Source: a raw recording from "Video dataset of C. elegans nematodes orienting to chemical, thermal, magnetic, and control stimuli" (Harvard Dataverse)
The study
The authors film groups of wild-type worms in six conditions to compare their behaviour in chemical, thermal or magnetic gradients and in controls. There is one movie per assay.

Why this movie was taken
It is a control for the magnetic assays. The coils carry the same current as for a 0.65 gauss field but antiparallel, giving no net field, only any heat or electrical disturbance. Nominally 20-30 day-1 adult N2 worms are placed in a droplet at the centre of a 10 cm agar square; they can crawl away only once it is absorbed, at an unrecorded time. Single greyscale USB-microscope view, no fluorescent marker; worms are small bright curves. About 56 µm/pixel, central ~36 mm only (inferred). 360 frames, 5 s apart, about 30 min (inferred, no clock). Assay rotation in the image is unknown. Worms can merge in clumps or cross the view edge; undulations are not resolved. Background subtraction dims static objects, including worms that stay put, and leaves dark halos around clumps. Fixed dark marks or crosses are plate features, reflections or pen marks of unknown meaning.

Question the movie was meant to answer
How do worms move and distribute over time when the coils are powered but produce no net magnetic field?

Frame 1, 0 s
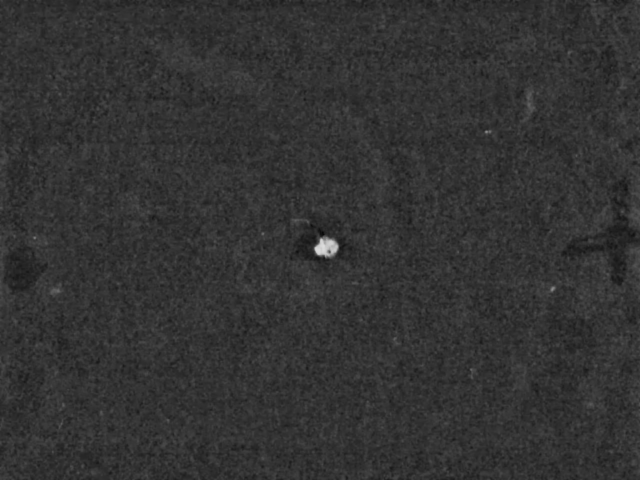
The system is a group of young adult *C. elegans*, nominally 20-30 hermaphrodites each about 1 mm long, starting from one point on a bare agar surface. A worm crawls by alternately contracting its dorsal and ventral body-wall muscles under motor neuron control, and it steers by mixing forward runs with reversals and sharp turns. In other work, worms taken off food first search locally with many turns, then make longer runs that disperse them. Sensory neurons bias those turns: AFD detects small temperature changes and has also been proposed, with dispute, to sense magnetic fields. Because the antiparallel currents cancel the field, any directional bias here would have to come from coil heat, electrical disturbance, other plate cues or chance; without one, the worms should spread roughly evenly.

At the start the worms are still confined together, packed into a single bright mass about 1.4 mm across, too tight to count individuals. Surface tension of the remaining liquid probably holds them there, since worms can thrash in a droplet but rarely break through its edge. A faint bent line beside the mass could be a worm lying still or the droplet's margin. No worm can be identified with confidence out on the agar, so dispersal has not visibly begun.

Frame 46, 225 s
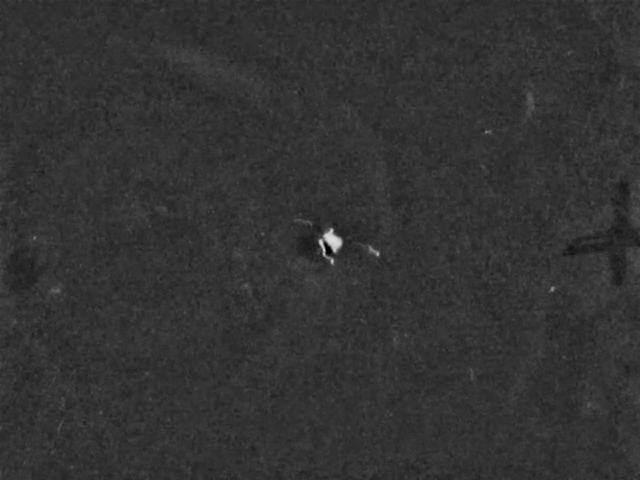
The worms are starting to break free, probably because the liquid has been absorbed enough for surface tension to loosen its hold and for their bodies to grip the agar. For the first 150 s or so the mass only changed shape, drawing into two unequal lobes as worms inside kept moving. By 190 s the smaller lobe had opened into thin, worm-like strands, and one now curves along the clump's edge, long enough to be one or two worms.

One worm has clearly left. It was not visible on the agar at 190 s, yet it now lies about 2.5 mm from the clump's centre, which implies at least roughly 60 µm/s, in keeping with ordinary crawling. The faint line behind it may be its track or part of its body. Most worms remain bundled, so a single exit says nothing about directional bias. The older bent line has shifted only slightly and stays unresolved.

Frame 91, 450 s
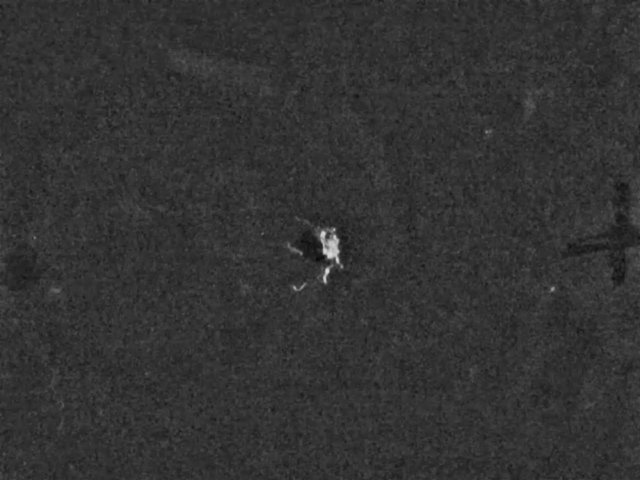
The group is loosening, but the worms that get out are still staying near the release point. The compact mass held until about 340 s, then became ragged, and separate bodies now show along its edges and in gaps within it. This probably reflects further loss of liquid, with worms pushing past one another as surface tension relaxes its grip.

The worm that had left did not simply crawl away. Between 230 and 245 s it curled tightly and doubled back, as in a sharp turn, and by 260 s it lay against a second worm that had slipped off the clump's edge near 240 s. The two lingered beside the clump. From 345 s worms moved out again and wandered 2-3 mm away on one side, while one that left another side near 415 s was back against the clump by 430 s. About three worms are now clear of the mass, 1.5-3 mm from its centre, one sharply bent, perhaps turning.

Turning back so soon fits the turn-rich local search described off food, although leftover moisture could also hold them. All three now lie on one side, too few to suggest bias. The old bent line has barely moved, making an actively crawling worm unlikely.

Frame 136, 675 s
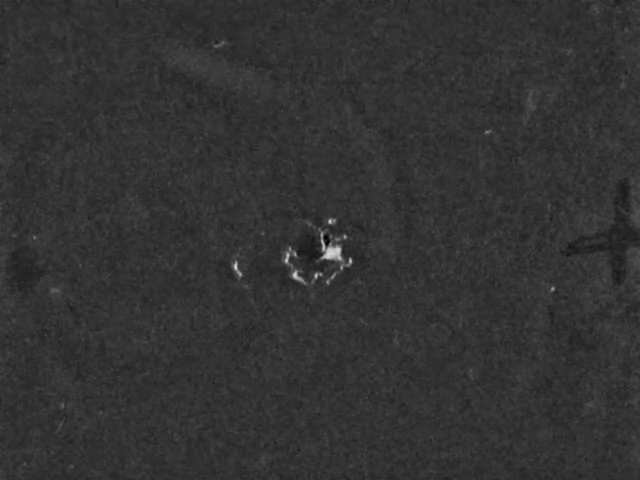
The worms are now leaving in numbers, and a few have switched from lingering near the release point to true dispersal. The packed core has shrunk to about 1 mm, while several worms, some touching end to end, form a broken arc around one side of it. That arc might trace the edge of the wet patch, where surface tension would still slow them, but contact between worms could also line them up.

Two worms are well clear, about 5 and 13 mm from the core. The farther one left the core near 560 s, crawled round the group, turned, and from about 615 s ran outward at roughly 280 µm/s. Around 650-660 s it stopped and backed slightly, then set off on a new heading at about the same speed. This is a long run broken by one reversal or turn, so fast dispersal still includes steering. The nearer one reached about 7 mm near 590 s, lingered, and has turned back toward the group.

A worm that left the opposite side near 495 s had rejoined the clump by 585 s, so exits are not one-sided and show no evident directional bias. The old bent line persists, favouring a margin or track.

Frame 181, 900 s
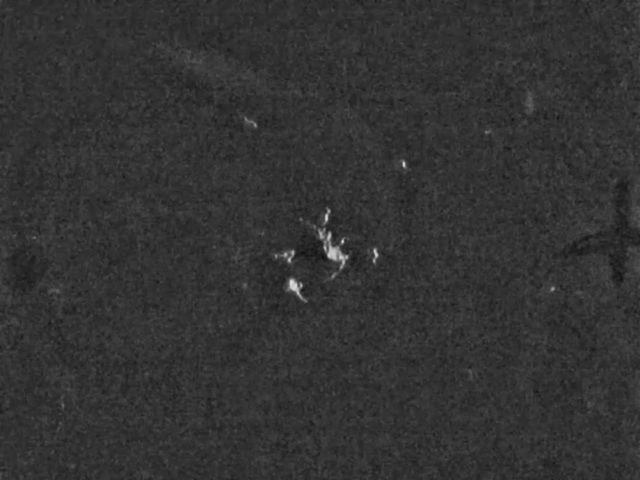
The worms are gradually dispersing, but departures come in fits, and many animals still linger or return. The arc broke up by 710 s as worms gathered into a second, smaller clump about 3 mm from the core. Such a short-lived arc fits contact or a shrinking wet edge better than a fixed one. N2 worms are generally weak aggregators, so this clump, which has held its place, may be kept together by leftover moisture.

The farthest worm kept running outward at roughly 260 µm/s and crossed the view edge near 720 s. The nearer one turned back and apparently merged with the second clump by about 745 s.

A looser phase followed, with worms out on several sides by 860 s. Two now lie about 6 and 9 mm out. The nearer had lingered about 6 mm away on one side from about 800 to 865 s, then curved off at roughly 170 µm/s. The farther left the group's edge after 860 s at about 150 µm/s. Another, out on the opposite side at 860 s, had returned to the second clump by 880 s. Exits in several directions, together with a pause and returns, suggest undirected search so far, though the sample is small.

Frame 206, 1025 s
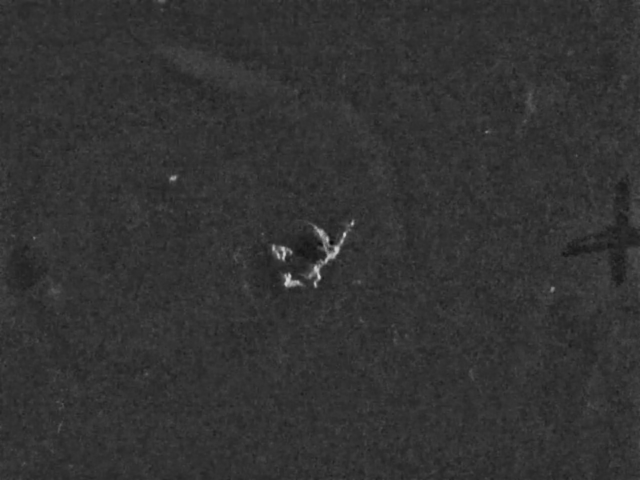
Most of the worms are still held near the release point while a few roam, and several sorties end in a return, so net dispersal nearly stalls over this interval. The main clump has loosened into a branched chain about 4 mm long, several body lengths of touching worms. With the two smaller groups, it partly surrounds a round dark mark about 1.4 mm wide. That mark has been there, beside the mass, since 0 s, so it is probably a fixed plate mark and not ground that the worms have emptied. Worms may line its rim through contact or leftover moisture.

The worm 6 mm out at 900 s ran past the group at roughly 170 µm/s and by 980 s was about 10 mm away on another side. It has since moved less than 0.5 mm and looks compact, fitting a pause or repeated reversals and turns. The one 9 mm out turned near 12 mm, then apparently ran to the view edge by 1005 s. Another, about 4 mm out at 1000 s, crawled back toward one of the smaller groups.

Recent sorties lean to one side, but they are too few and too often reversed to show bias.

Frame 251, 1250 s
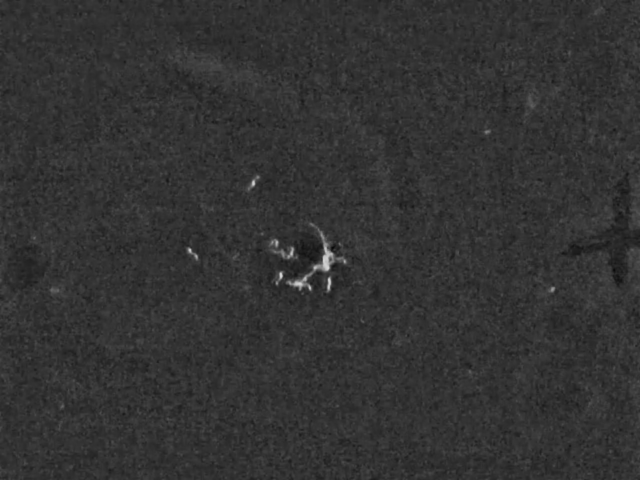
The worms remain split between a majority that keeps leaving and rejoining the release area and a few that roam. The chain broke apart by 1060 s, with worms out to about 4 mm on several sides, but by 1140 s most were again bundled around the fixed dark mark. The persistent thin curve runs along that mark's rim and stays put while worms come and go, so it is not a worm; a dried droplet margin, a track or a plate feature remain possible. Worms could also line up there by contact.

The worm paused about 10 mm out stayed there until 1060 s. It then resumed crawling, reoriented toward the group, and slowed again, ending about 5 mm away. Such alternation of runs and slow, probably turn-rich phases fits search behaviour.

Another worm, seen 13 to 16 mm out from 1140 to 1210 s, crossed the view edge by about 1230 s. A fresh outlier lies about 7 mm away. These distant worms share one side, but repeated sightings and few animals make a bias unproven.

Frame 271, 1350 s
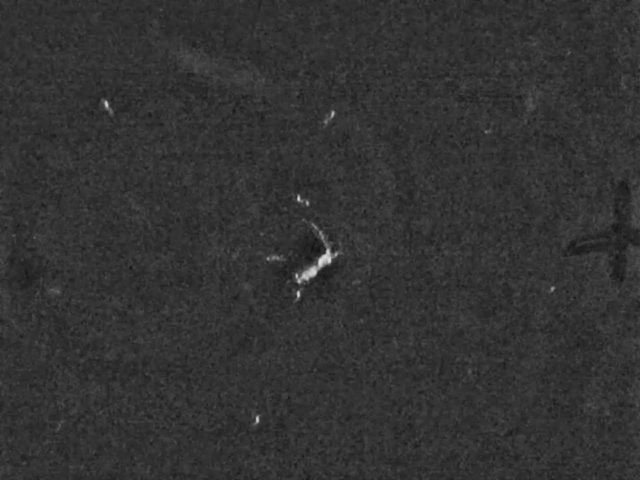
The worms continue to disperse a few at a time, and the interval shows how search alternates between turning and running. The outlier about 7 mm away at 1250 s reoriented at low net speed until 1315 s, then ran outward at roughly 180-200 µm/s and now lies about 14 mm out. The worm about 5 mm away stayed put, compact or curled, until 1300 s, consistent with a pause or repeated turning. It then turned toward the group and crossed close to it, straightened into an outward run, and is now about 7 mm out. A second worm left the group's edge near 1315 s and has slowed about 3 mm out.

A worm also left the opposite side after 1300 s, reaching about 10 mm at up to 200 µm/s. Departures in nearly opposite directions weaken the one-sided pattern noted at 1250 s and fit undirected search.

Most remaining worms have drawn together into a dense bar about 2.7 mm long, against the rim of the fixed dark mark, probably held by contact or residual moisture.

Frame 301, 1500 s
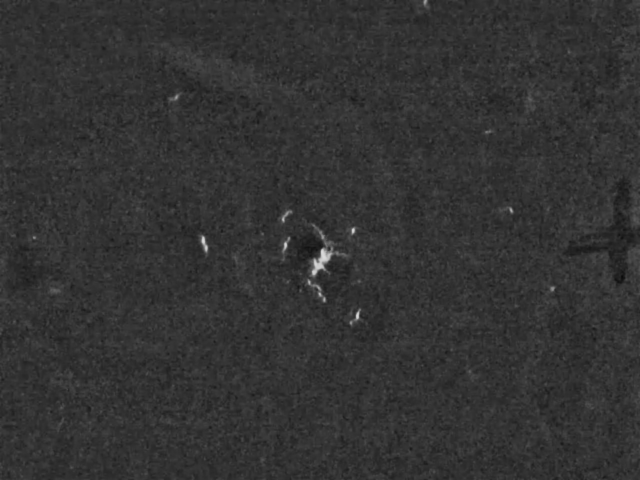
The worms are now leaving on several separate courses, and the mix of long runs and slow phases fits individual search better than a shared heading. The 14 mm outlier probably crossed the view edge soon after 1370 s, still moving at about 200 µm/s. The worm 7 mm out ran to about 14 mm, then slowed and reoriented near the edge. The one about 3 mm out took a winding path to 12 mm. Another moved more steadily from near the clump after 1425 s, at about 100-130 µm/s, and now lies 11 mm away on a different side.

Distance is not always kept: the worm on the opposite side ran on to the view edge near 1375 s. A worm, probably the same one, came back in from that edge at about 1385 s, approached to about 9 mm, then curved around the group and is now 7-8 mm out.

The bar frayed and re-formed, leaving a core near 2 mm with several worms close around it. Moisture is probably holding it less firmly, though contact remains possible. The thin curve stays put while worms come and go, so it is a fixed feature, not a worm. Headings differ, although more of the worms seen to leave the view have gone over one side than any other.

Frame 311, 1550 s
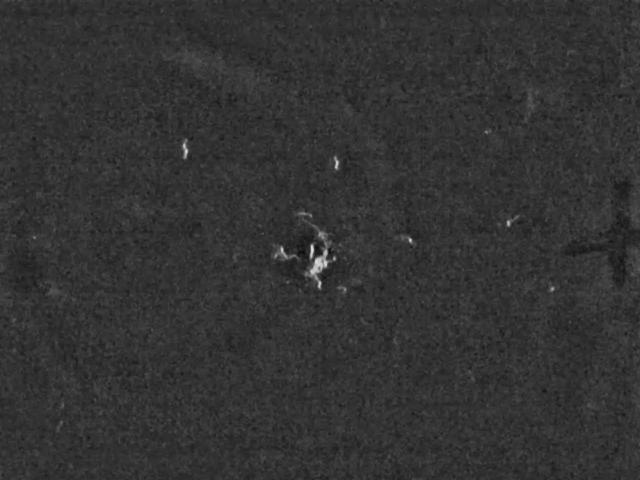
The worms that are free keep alternating fast runs with short slow phases, and two more have probably left the view. One, about 12 mm out, sped up to roughly 190 µm/s and crossed the edge by 1540 s; the worm that had reoriented at 14 mm also disappeared by then. The worm that had curved round the group ran at about 160 µm/s until 1525 s, slowed and turned for some 15 s, then set off again, now about 10 mm out. Another left the clump's surroundings after 1525 s at about 155 µm/s, and a further one set out on a different side after 1530 s. The worm 11 mm away made little net progress, consistent with repeated turning.

Several of these runs head into the same half of the plate, too few to show bias, especially as others linger or return.

The core loosened and tightened again. One worm now lies on the fixed dark mark, as others have before, so that area is no barrier to crawling.

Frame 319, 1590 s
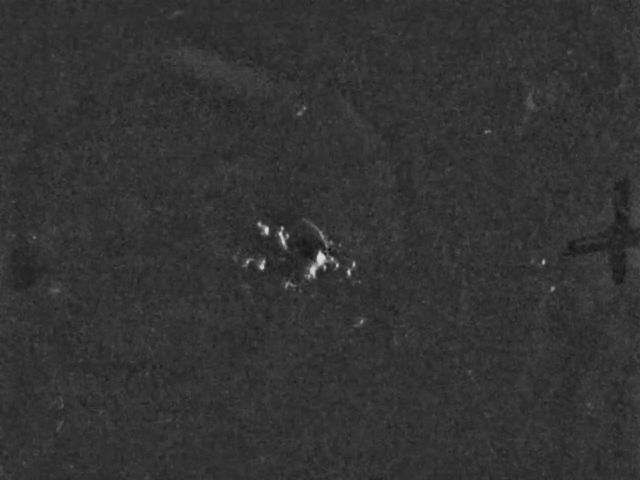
The worms are loosening their hold on the release site, with more now searching nearby than breaking away. By 1570 s several had separated from the core, and five or more now lie 2-4 mm from it on several sides. Those across the fixed dark mark have made little net progress since 1575 s, which fits turn-rich local search, though damp agar could also slow them. The worm on that mark soon left it, and the core is now a dense bar about 1.7 mm long. The thin curve stands bare and unmoved, confirming that it is not a worm.

Farther out, one worm ran at roughly 240 µm/s, then bent its course near the view edge, about 16 mm out. A second ran at about 170 µm/s until 1570 s, then slowed and reoriented 8 mm out. A third arced around the core at about 155 µm/s, and the formerly slow one 11 mm out turned and resumed outward to about 12 mm. These independent course changes suggest individual search rather than a shared cue.

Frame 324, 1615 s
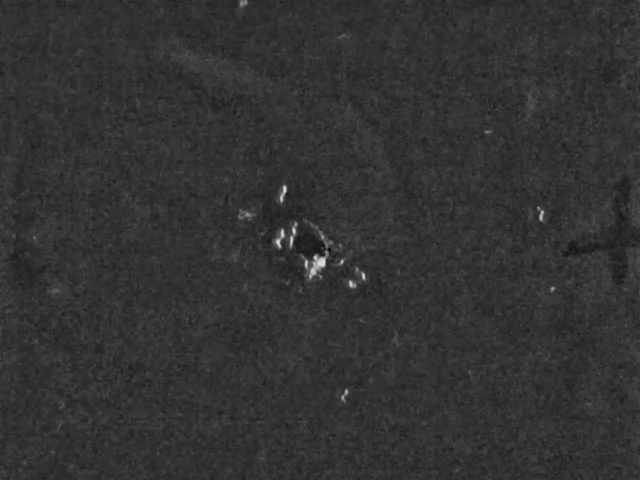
The worms far from the release site have now mostly settled into forward runs, while those near it still mix turning with short sorties. One that had slowed and reoriented 8 mm out resumed running at about 190 µm/s and is now nearly 13 mm out, bending sideways. The one that had arced around the core straightened into an outward run at about 170 µm/s on nearly the opposite side. The fast worm near the view edge turned to travel along it, slowing or beginning to leave the view after 1610 s, and another, about 12 mm out, crawled across the outward direction. Such divergent paths fit individual search rather than a shared cue.

Closer in, worms across the fixed dark mark split up: one moved outward, another became sharply bent, probably turning, and at least one came back to lie against the mark's rim. Two or more worms on the opposite side edged outward. The core stays dense, so contact or residual moisture may still hold the rest.

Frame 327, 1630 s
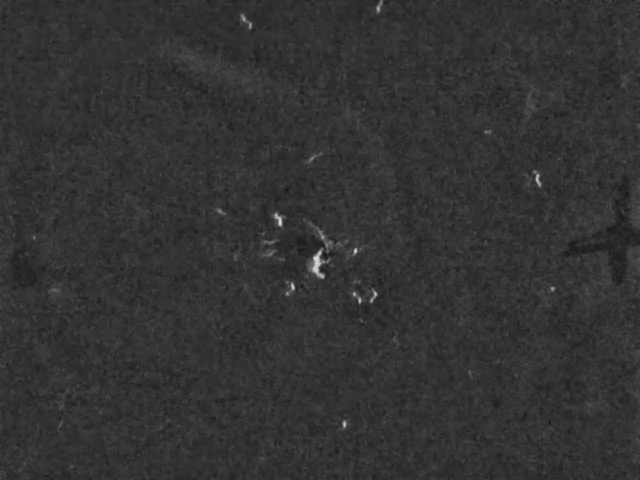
The worms are still thinning out from the release point, each on its own course. One that had left the group's edge ran steadily at about 165 µm/s and is now about 6 mm out. The worm crossing sideways 12-13 mm out kept to that course at about 135 µm/s. The one that had resumed running after its slow phase curved along at about 190 µm/s and has nearly reached the view edge. The runner on the opposite side held about 140 µm/s until 1625 s, then slowed sharply about 9 mm out, perhaps pausing or turning. The fast worm at the edge did not leave, as considered at 1615 s: it changed direction after 1620 s and headed back inward, consistent with a reversal or turn.

Nearby, the sharply bent worm of the last note may have been two in contact, since two bodies separated there by 1620 s. Worms briefly lined up around the fixed dark mark, then scattered, so contact there is transient. The core shrank to about 1.5 mm. No shared heading emerges.

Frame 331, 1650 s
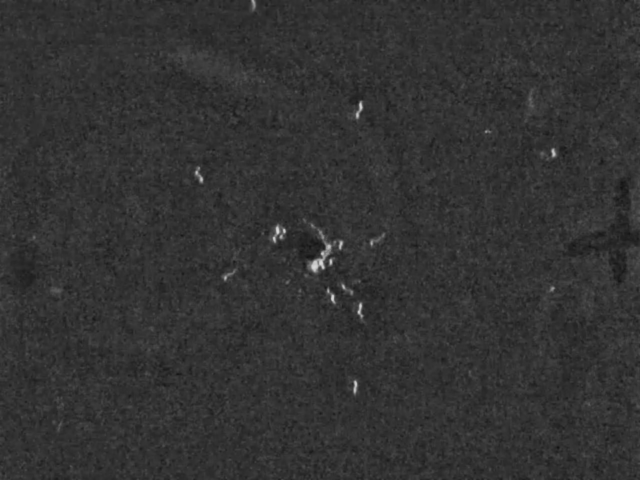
The worms keep alternating runs with short slow phases, and the release group is breaking up further. The core frayed from a dense bar into separable bodies, leaving about 1 mm packed tightly; one worm leaves its end after 1645 s at roughly 160 µm/s. Another appears to have crossed the fixed dark mark at about 200 µm/s to join its rim, so worms crawl there at ordinary speed. Two or three worms across the mark stay close together, consistent with local turning or contact.

Farther out, the runner at 6 mm sped up from about 160 to 230 µm/s as it bent its course, reaching 8.6 mm. A worm on another side has reached 8 mm. The one that slowed 9 mm out turned back, probably after a reversal. The worm at 13 mm paused briefly, then resumed outward. The edge worm's inward turn was brief: it stalled by 1640 s and headed out again. One worm left the view. Outward and returning paths still argue against a shared heading.

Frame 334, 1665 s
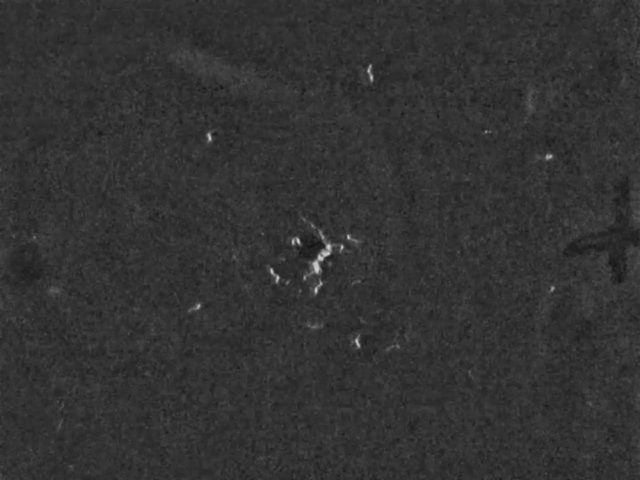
The worms are still trading places between local search and dispersal, and the last tight cluster is opening up. The roughly 1 mm packed core has drawn out into a thinner chain about 3 mm long, with bodies projecting from its ends, so whatever contact or moisture holds it is now weak. A nearby outlier appears to have rejoined it, while another worm came about 1.5 mm back toward the group. Across the fixed dark mark, the close pair separated: one crawled around the group at about 155 µm/s, while the other ran to the mark's rim, stayed, and bent sharply, probably in a tight turn.

Farther out, three worms ran outward on different courses at about 140-170 µm/s, now 7-11 mm from the core. The one that had turned back crossed sideways at about 210 µm/s, 6-7 mm out. The 14 mm worm did not continue outward: it stalled, reoriented and edged inward. The edge worm finally left the view. Headings remain unshared.

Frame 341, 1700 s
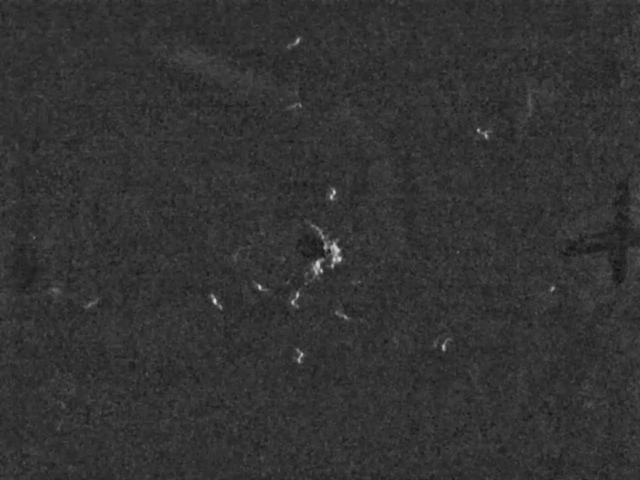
The worms are still exchanging between cluster and open agar, but more are now searching away from the release site. At first the traffic ran inward: by 1675 s the sharply bent worm had apparently crossed the fixed dark mark, and others nearby had rejoined the chain, so the opening noted at 1665 s was partly reversed. Between 1680 and 1690 s worms left again on different sides, and at least three now lie 3-4 mm out. The chain has split into two loose clusters along the mark's rim, so contact or moisture probably holds worms only briefly.

Farther out, one worm ran outward at about 170 µm/s to 13 mm. Three others curved or crossed sideways at about 145-190 µm/s, 6-12 mm out, the innermost having gone straight past the group. The 14 mm worm came back to about 11 mm and slowed, while another stalled near 9 mm, both perhaps turning. About ten worms are now clear of the clusters in several directions, favouring undirected search.

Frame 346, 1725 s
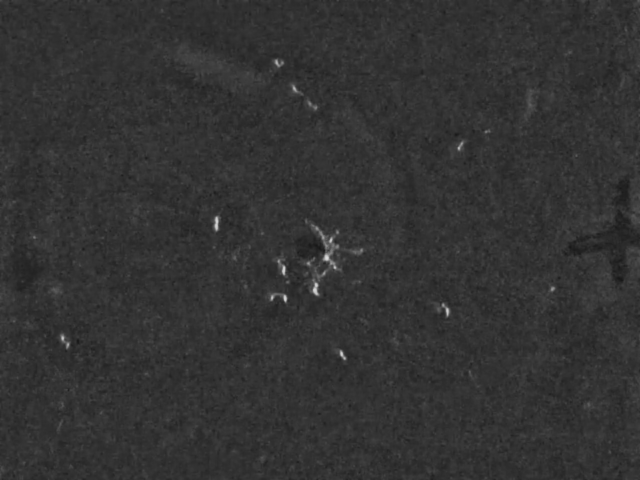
The worms at the release point are coming apart into separable bodies, while many of the roaming ones turn instead of dispersing further. The two clusters drew out into parallel strands by 1715 s and are now an open network, with one body reaching outward since 1720 s. Any remaining contact or moisture therefore binds them weakly. Two worms linger about 3 mm away, beyond the fixed dark mark. One of them, if it is a single worm, has held a sharp bend for at least 5 s, consistent with turning.

Farther out, one worm that had left the group's edge near 1685 s ran at roughly 260 µm/s straight to a slower worm about 8 mm away. They touched near 1720 s and separated within seconds, so contact alone need not hold them. Another ran inward at about 210 µm/s, then stalled 11 mm out. The outermost on the opposite side turned after 1720 s, one circled the group steadily at about 175 µm/s, and another curved inward and then out. No shared heading appears.

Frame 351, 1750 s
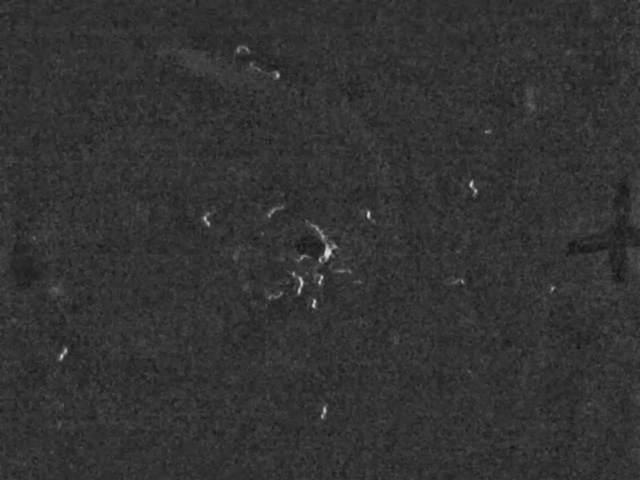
The worms have largely broken up the cluster, and most of those released are searching nearby. The open network fragmented through 1740 s, leaving a core of about 1 mm; roughly eight separate bodies now lie within about 4 mm on several sides. Any remaining contact or moisture can therefore hold only a few animals.

One worm rounded the fixed dark mark at about 170 µm/s, slowed after 1740 s, and then curved across the group's far side. Another left the core's outer side and bent its course about 3 mm out. The sharply bent worm straightened but hardly moved away, consistent with a turn without a run.

Farther out, only one worm dispersed steadily, at about 140 µm/s, reaching 9 mm. One crawled sideways more slowly, while two stalled about 7 mm out. The outermost on one side moved inward by nearly 1 mm and back, probably through reversals. After the brief contact of 1720 s, one of those two worms met the animal stalled 11 mm out by 1730 s, and the other closed in near 1740 s. All three are still within about 2 mm of one another, so this contact outlasts the earlier one. Still no shared heading emerges.

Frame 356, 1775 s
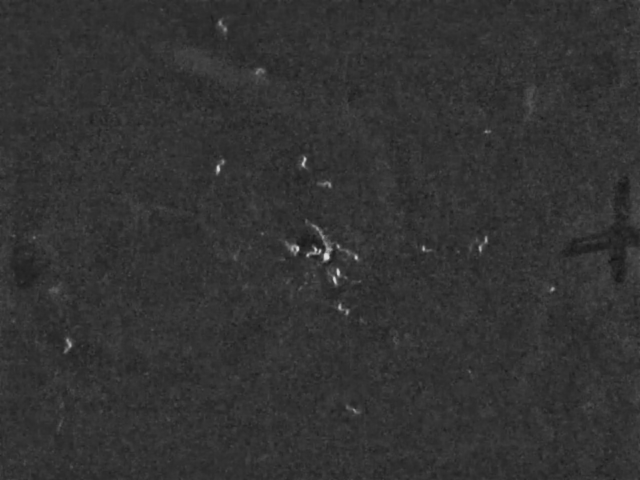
The worms briefly regathered at the release point and then loosened again, so the break-up seen at 1750 s was partly reversed. By 1760 s those across the fixed dark mark had crawled back to its rim, but by 1775 s separate bodies project outward, leaving a core under about 0.5 mm. One body forms a small loop, either a tightly curled worm, perhaps turning, or two in contact. Another lingers about 3 mm away. Return and re-exit within seconds fit local search and passing contact better than trapping by liquid.

Farther out, the three worms that had gathered at 1750 s drew apart; one of them left the view after 1765 s, another stayed near the edge, and the third hardly moved, sharply bent, about 11 mm out. Two others converged about 4 mm from the core, touched or nearly touched near 1770 s, then separated. One about 7 mm out curved round and ran inward at roughly 200 µm/s, while two crossed sideways at about 130 µm/s. Another, 9 mm out, moved inward, stalled and veered away, and the outermost, on another side, also stayed put. Headings remain unshared.

